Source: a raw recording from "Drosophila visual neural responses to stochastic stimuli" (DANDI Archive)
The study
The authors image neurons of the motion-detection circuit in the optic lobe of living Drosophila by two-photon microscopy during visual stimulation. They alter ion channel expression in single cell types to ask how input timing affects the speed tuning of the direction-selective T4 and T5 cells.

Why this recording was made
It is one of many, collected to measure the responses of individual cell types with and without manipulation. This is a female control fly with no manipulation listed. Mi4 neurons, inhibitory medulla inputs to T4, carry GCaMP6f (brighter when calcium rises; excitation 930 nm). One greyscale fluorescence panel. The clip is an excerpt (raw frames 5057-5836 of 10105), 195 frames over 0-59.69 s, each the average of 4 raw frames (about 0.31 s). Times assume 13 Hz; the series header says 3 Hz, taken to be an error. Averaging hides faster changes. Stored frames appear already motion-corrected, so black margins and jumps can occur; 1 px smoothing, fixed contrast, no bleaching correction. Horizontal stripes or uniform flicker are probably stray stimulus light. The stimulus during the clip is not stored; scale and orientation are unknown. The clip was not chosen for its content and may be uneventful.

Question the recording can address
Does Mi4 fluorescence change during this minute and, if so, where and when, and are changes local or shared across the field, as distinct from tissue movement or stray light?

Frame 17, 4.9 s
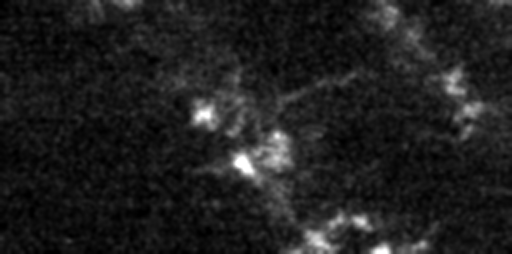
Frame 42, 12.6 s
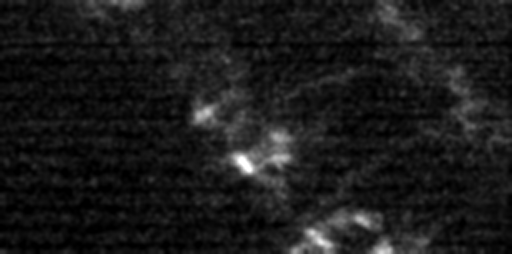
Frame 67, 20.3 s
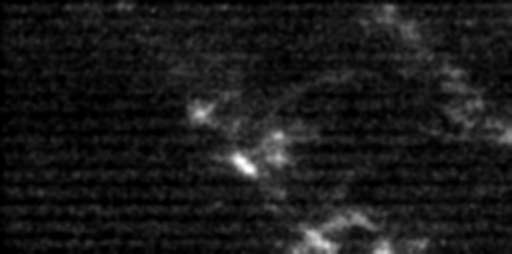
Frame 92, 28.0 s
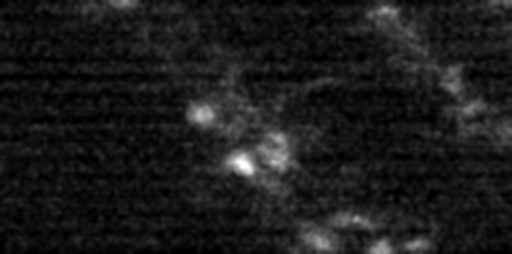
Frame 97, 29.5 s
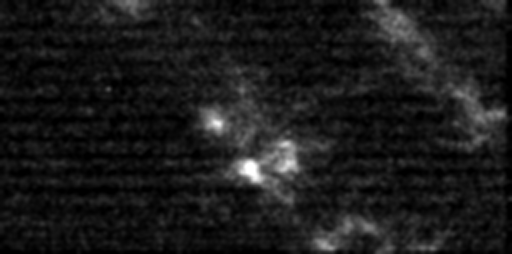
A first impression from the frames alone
Mi4 fluorescence rises with flicker although mean leaked light does not. Seen: stripes alternate with broad bands about every 5 s. The spot, loop and far chain tend to brighten over seconds during the bands, with clear maxima at 6.8, 16.6 and 56.9 s, then fade under the stripes. Dark tissue between them does not follow. Measured in the earlier summary: the spot is about 40% brighter late in flicker than late in the steady periods, while mean stray light is nearly equal. Known: Mi4 responds to local brightening with a slow, sustained signal. Inference: Mi4 calcium may follow the fluctuations as well as mean luminance, for example because brightening raises calcium more than darkening lowers it. A depth change linked to the stimulus is the main rival.

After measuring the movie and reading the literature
Mi4 fluorescence climbs during flicker, then fades
In a fly's motion-detection circuit, one type of inhibitory neuron grows brighter over a few seconds each time the stray light turns from a steady to a flickering pattern and dims again afterwards, although the average stray light does not rise, but a small shift in depth cannot be ruled out as part of the cause.

Mi4 neurons deliver inhibition to T4, the fly's detector of moving bright edges. Does their calcium follow only mean brightness, or also how much light fluctuates? Stray light is a rough record of the stimulus here: fine stripes, taken as a steady screen, alternate every 5 s with irregular bands, taken as slow flicker. Mean leak is almost equal (116.3 flicker, 117.9 steady), and allowing for display clipping it is 3-5% lower in flicker.

What is seen is solid. The spot, loop and chain are brighter late in flicker than late in the steady period in 5 of 5 complete cycles, by 42-61% on average. Lower arbours rise only 9-22%, and not in every cycle. Dark tissue stays flat. Cycle-rotation surrogates give p = 0.0003 to 0.003 for these structures. Cycle 4 is weak.

Two of four other controls repeat it, smaller, in 5 of 5 and 6 of 6 cycles (8% and 10%), making three of five. A third points the same way but moves too much. The fourth control and the single cacophony-RNAi fly do not lock (p 0.47, 0.50), and in the latter only one of five cycles rises.

The decisive control, a calcium-insensitive marker, does not exist in these data. Substitutes disagree. Correcting for lateral shift and pattern similarity leaves the main effect intact (1.31), as does matching local shape. Matching the whole-field pattern shrinks it to 1.10-1.15. Regressing out sharpness and four pattern components leaves 1.05 in the main clip, 1.01 and 0.98 in the repeating flies. The last correction also removes genuine calcium change that differs between structures, so it does not disprove calcium; but a depth change cannot be excluded. I put calcium as the main cause at about 62% and depth at about 22%.

The mechanism is untested. Leak did not predict fluorescence frame by frame in the main clip; each stored frame averages 0.31 s, which hides fast responses and prevents a test of asymmetry. Indicator nonlinearity, recovery from the steady period, or a real brightness difference at the receptive fields (leak is 3-4% higher in flicker in both repeating flies) could also serve. Averaging, smoothing and registration cannot themselves create a 10 s rhythm in step with the stimulus, but prior motion correction may hide movement, and a one-minute excerpt gives only five full cycles.

The source paper was unreadable and the record is silent. The nearest paper opened, PMC8371135, uses noise after grey in other cells. A mean rise under flicker is an ordinary kind of nonlinear response. The practical point is that filters measured with this alternation may ride on a slow drift. Raw 13 Hz frames and the stimulus log would settle much of it.

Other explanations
1. Stimulus-linked depth or brain movement as the main cause: about 22% (as a contributor about 50%). For: pattern correction removes most of the ratio, sharpness lower late in flicker (0.218 v 0.238), blurred or shifted frames, 22% of variance explained by leak plus shifts. Against: shift and similarity correction and local matching leave the main effect; structures rise nearly everywhere.
2. Screen truly brighter in flicker at the imaged receptive fields: about 10%. For: leak is only a whole-screen proxy with unknown offset; it is 3-4% higher in flicker in both repeating flies, per cycle 1.03-1.08 in rec_15982447, though its dark mask may contain neuropil. In rec_15982447 leak lags alone explain 44% of variance, from either cause. Against: in the main clip leak is equal or lower, and 3 of 5 cycles have lower leak in flicker (0.90, 0.92, 0.88) while the structures still rise.
3. Steady period lowers the signal (slow recovery or adaptation) instead of flicker raising it: about 20% as an alternative reading; the repeating cycle confounds the two.
4. Indicator supralinearity instead of neural asymmetry: about 20% as the nonlinearity; not separable.
5. Leaked light added to the signal: under 3%.
6. Chance or behavioural state: about 3%.
Items 3 and 4 are readings within a real calcium change and overlap the main explanation.

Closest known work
Nearest paper opened: PMC8371135 (passages). Same: fly T4/T5 input cells, calcium imaging, noise after a 3 s grey background. Differs: it measures OFF-pathway cells (Tm9, Tm2, CT1) and receptive fields; it only cites that a model needs Mi4 to respond linearly to ON and OFF. What is left as new is a mean rise of Mi4 fluorescence in flicker at near-equal leaked light, in 3 of 5 control clips, cause unproven.
PMC11450186 (opened): luminance gain control in Tm9; the passage does not concern Mi4. PMC8967382 (opened): sustained luminance signals in L1 and L3. PMC6338461 (opened): Mi4 gets L1/L3 input via L5 and Mi9; anatomy. PMC13211874 (opened): L5 as the main Mi4 input; no Mi4 flicker level. PMC13643278 and PMC10752861 (opened): no match. One guessed id was unavailable. From memory, unread leads: contrast adaptation and normalisation in T4/T5 inputs, and Mi4 filter measurements; these may already show it.

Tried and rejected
Additive leak: row-matched subtraction keeps the effect. Linear leak history, lags 0-3.4 s: 2% of variance in the main clip, but 44% in rec_15982447, so not rejected there. Mean leak per epoch does not order the peaks. Display clipping: works against the effect in mean leak. Frame-by-frame drive by leak: nothing in the main clip; the method does detect a weak positive relation in rec_15982666 (0.17-0.18 against null 0.12), so it can work, but 4-frame averaging limits it. Better focus in flicker: rejected, sharpness is lower. Depth shift: not rejected; pattern correction removes most of the ratio.

